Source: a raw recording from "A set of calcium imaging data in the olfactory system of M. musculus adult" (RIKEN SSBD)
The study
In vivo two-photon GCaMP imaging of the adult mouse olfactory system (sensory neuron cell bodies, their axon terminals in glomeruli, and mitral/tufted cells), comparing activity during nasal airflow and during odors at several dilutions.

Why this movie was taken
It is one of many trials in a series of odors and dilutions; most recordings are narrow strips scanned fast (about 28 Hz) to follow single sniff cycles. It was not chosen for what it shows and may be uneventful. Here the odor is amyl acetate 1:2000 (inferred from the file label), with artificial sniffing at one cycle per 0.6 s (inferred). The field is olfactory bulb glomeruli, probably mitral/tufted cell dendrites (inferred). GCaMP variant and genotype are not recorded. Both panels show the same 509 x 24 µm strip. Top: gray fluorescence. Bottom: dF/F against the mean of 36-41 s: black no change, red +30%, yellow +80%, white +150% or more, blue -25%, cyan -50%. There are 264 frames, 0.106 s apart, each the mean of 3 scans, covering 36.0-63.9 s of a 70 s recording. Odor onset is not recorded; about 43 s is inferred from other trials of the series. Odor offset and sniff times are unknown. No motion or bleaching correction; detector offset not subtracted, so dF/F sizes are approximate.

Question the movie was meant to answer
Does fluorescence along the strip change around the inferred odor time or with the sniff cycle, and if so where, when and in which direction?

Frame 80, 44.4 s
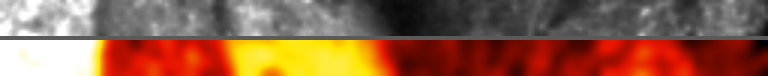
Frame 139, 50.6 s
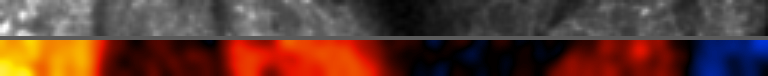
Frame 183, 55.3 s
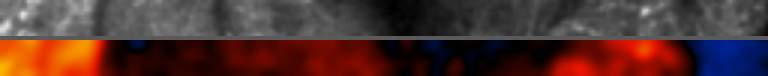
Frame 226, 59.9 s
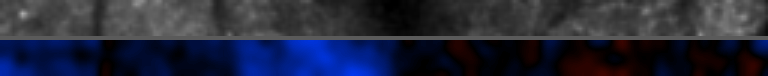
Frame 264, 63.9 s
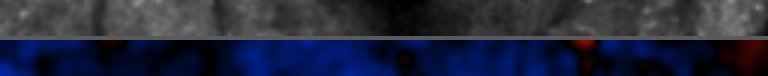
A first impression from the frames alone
Long post-odor depression of tonic calcium and airflow response, not scaled to odor response size. Seen: after the last odor-sized rise (about 55.0 s) this territory falls to 15-20% below its pre-odor mean, under its own airflow troughs. It stays there until the end at 63.9 s with only slight recovery, and its 0.6 s swing is about a third of its pre-odor size. The outermost territory, which had the larger and longer odor response, ends only about 7-8% low. The dome dips briefly, to about 57 s, and regains nearly its full airflow rhythm. The depression is therefore not proportional to the preceding calcium load; it is deepest where airflow drive was strongest before odor. Inference: odor adaptation of the receptor neurons that also supply tonic airflow drive, or lasting inhibition confined to one glomerulus, would remove both the calcium floor and the sniff swing. Indicator drift should affect all territories more evenly.

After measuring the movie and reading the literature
One glomerulus loses airflow rhythm after odor
In one recording, after a roughly 12-second odor, one of five measured spots in a mouse's smell center stayed dim for over 8 seconds and kept only about a quarter to a third of its pulsing with each artificial sniff, while another spot with a fairly similar odor response regained most of its rhythm within about 2 seconds; the cause is untested.

What cannot be settled comes first: there is one trial, no blank, no imaging of receptor axons and no airflow trace, so cause is untested.

What is seen is clear. Five territories along the strip pulsed with the 0.6 s artificial sniff. Territory C, beside the dark gap, pulsed most strongly, with a 17% swing. Amyl acetate raised calcium from about 43.4 to 55.3 s. Afterwards C, 1 of 5, fell about 19% below its earlier mean and kept 23% of its swing, rising to 36% in the last 3.5 s. Within the baseline its swing never left 89-111% of average. Recovery was steady but incomplete when the excerpt ended. Color decoding, averaging of three scans, drift and motion do not produce this: the gray panel gives the same swing fractions, averaging lowers all swings by the same 5%, C's baseline was rising, and image shifts were about a tenth of a native pixel. The absolute depth depends on an unknown detector offset.

The dome, E, is the useful comparison. Its odor response was similar though somewhat smaller (peak 92% against 113%, mean 34% against 45%), but it dipped for about 2 s and then kept 84-89% of its swing. Odor response size does not predict the fall across the five (r 0.18).

Could C's dimming be the missing airflow-driven calcium itself? A slow indicator holds a standing level between sniffs; C's offset decay of 0.44 s predicts about 13 of its 19 points. C's mean and swing also recover together (r 0.91 over 12 cycles, 0.61 after detrending). This holds for C only. The link across territories vanishes into weak correlation without C (r 0.39, n = 4). Territories A, B, D and the far right all fall by about 4-6%, the far right without losing any swing, so some shared fall has another source, possibly drift. E and D show no cycle coupling after odor.

Adaptation of receptor neurons that carry both odor and airflow to C is the simplest cause (about 50%). Inhibition confined mainly to C is a serious rival (about 30%): a third of the fall exceeds the swing prediction, and D lost about a third of its swing with almost no odor response, which adaptation of its own receptors does not readily explain.

The nearest paper opened, PMC4585128, shows glomerular odor responses reduced after 30 s of odor, attributed to the periphery. What is left as new is loss of airflow rhythm with resting signal in one glomerulus while another recovers. The likely source paper could not be opened. Repeat trials across dilutions, blanks and axon-terminal imaging would decide.

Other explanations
1. Inhibition confined mainly to C (lateral or feedforward): would cut swing and mean. For: about a third of C's fall exceeds the swing prediction; D loses swing with almost no odor response, as lateral effects could do. Against: E keeps 84-89%. About 30%; not excluded.
2. After-effects in the output cells or synaptic depression: expected to grow with local calcium load. Fall against odor mean r 0.18 (n = 5). But cells in different glomeruli may differ. About 12%.
3. Bleaching, drift, motion, focus, color mapping: C's baseline rose (+0.55 %/s); shifts about 0.1 native pixel; bright B falls only 2-4%; C recovers. Under 5% for C. Cannot be excluded for A (baseline -0.59 %/s) or for the shared 4-6% fall.
4. Weaker or changed airflow after odor: D and E retain 1.67 Hz. Under 5% as the cause of C's loss; could contribute to the partial losses in B and D.
5. Residual odor keeping receptors adapted: a variant of the preferred explanation, untestable without a stimulus trace.

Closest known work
Nearest opened: PMC4585128. A 30 s odor cuts later mitral/tufted glomerular odor responses to 70% at 1 min, recovering by 6 min, attributed to receptor-neuron adaptation. Same: response loss after odor in glomeruli. Differs: odor test pulses, wide field. Left as new: loss of the airflow rhythm together with resting signal, in 1 glomerulus of 1 trial.
PMC8059884 (passages opened): mitral/tufted suppression usually comes with glutamate input below baseline. Differs: scored from odor onset to 0.5 s after offset; no airflow swing.
PMC8474650 (passages opened): the bulb itself contributes to adaptation of output, supporting a bulbar rival. Differs: repeated odor pulses.
PMC6597857 (passages opened): clean-air inhalation responses in 9.5% of superficial tufted cells. Differs: no post-odor loss in the passages read.
PMC5906445 (passages opened): cites mechanosensitive receptor neurons as the presumed source of airflow entrainment. No adaptation test in the passages read.
Lecoq et al. 2009: cited in these papers, not found in search, not read.

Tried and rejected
Rejected: scaling with odor response (block R2 0.07; r 0.18, n = 5) or brightness (rank correlation -0.08); motion or falling baseline as cause in C; complete halt of airflow (D and E keep rhythm).
Narrowed on rechecking: the strip-wide fit of fall to lost swing (R2 0.93, 28 correlated blocks; -0.76 outside C) is not a general rule. It is carried by C between territories; within C r 0.88, within D-E 0.73, within A-B 0.17, and dF/F gain is shared between the two quantities.
Averaging and excerpting: the mean of 3 scans lowers a 1.67 Hz swing by a constant 5%, so it cannot change swing ratios. Blurring of 4 um is far narrower than C (about 86 um). The excerpt ends at 63.9 of 70 s, so recovery is truncated. Detector offset and black level alter depth, not swing ratios. Out-of-focus signal from neighbors could contribute to C's residual swing and to D's loss.
Not resolved: phase shift in C (-53 to -44 degrees, SEM 8). Dome phase moved 1 to 31 degrees (SEM 4), unplanned, not pursued.

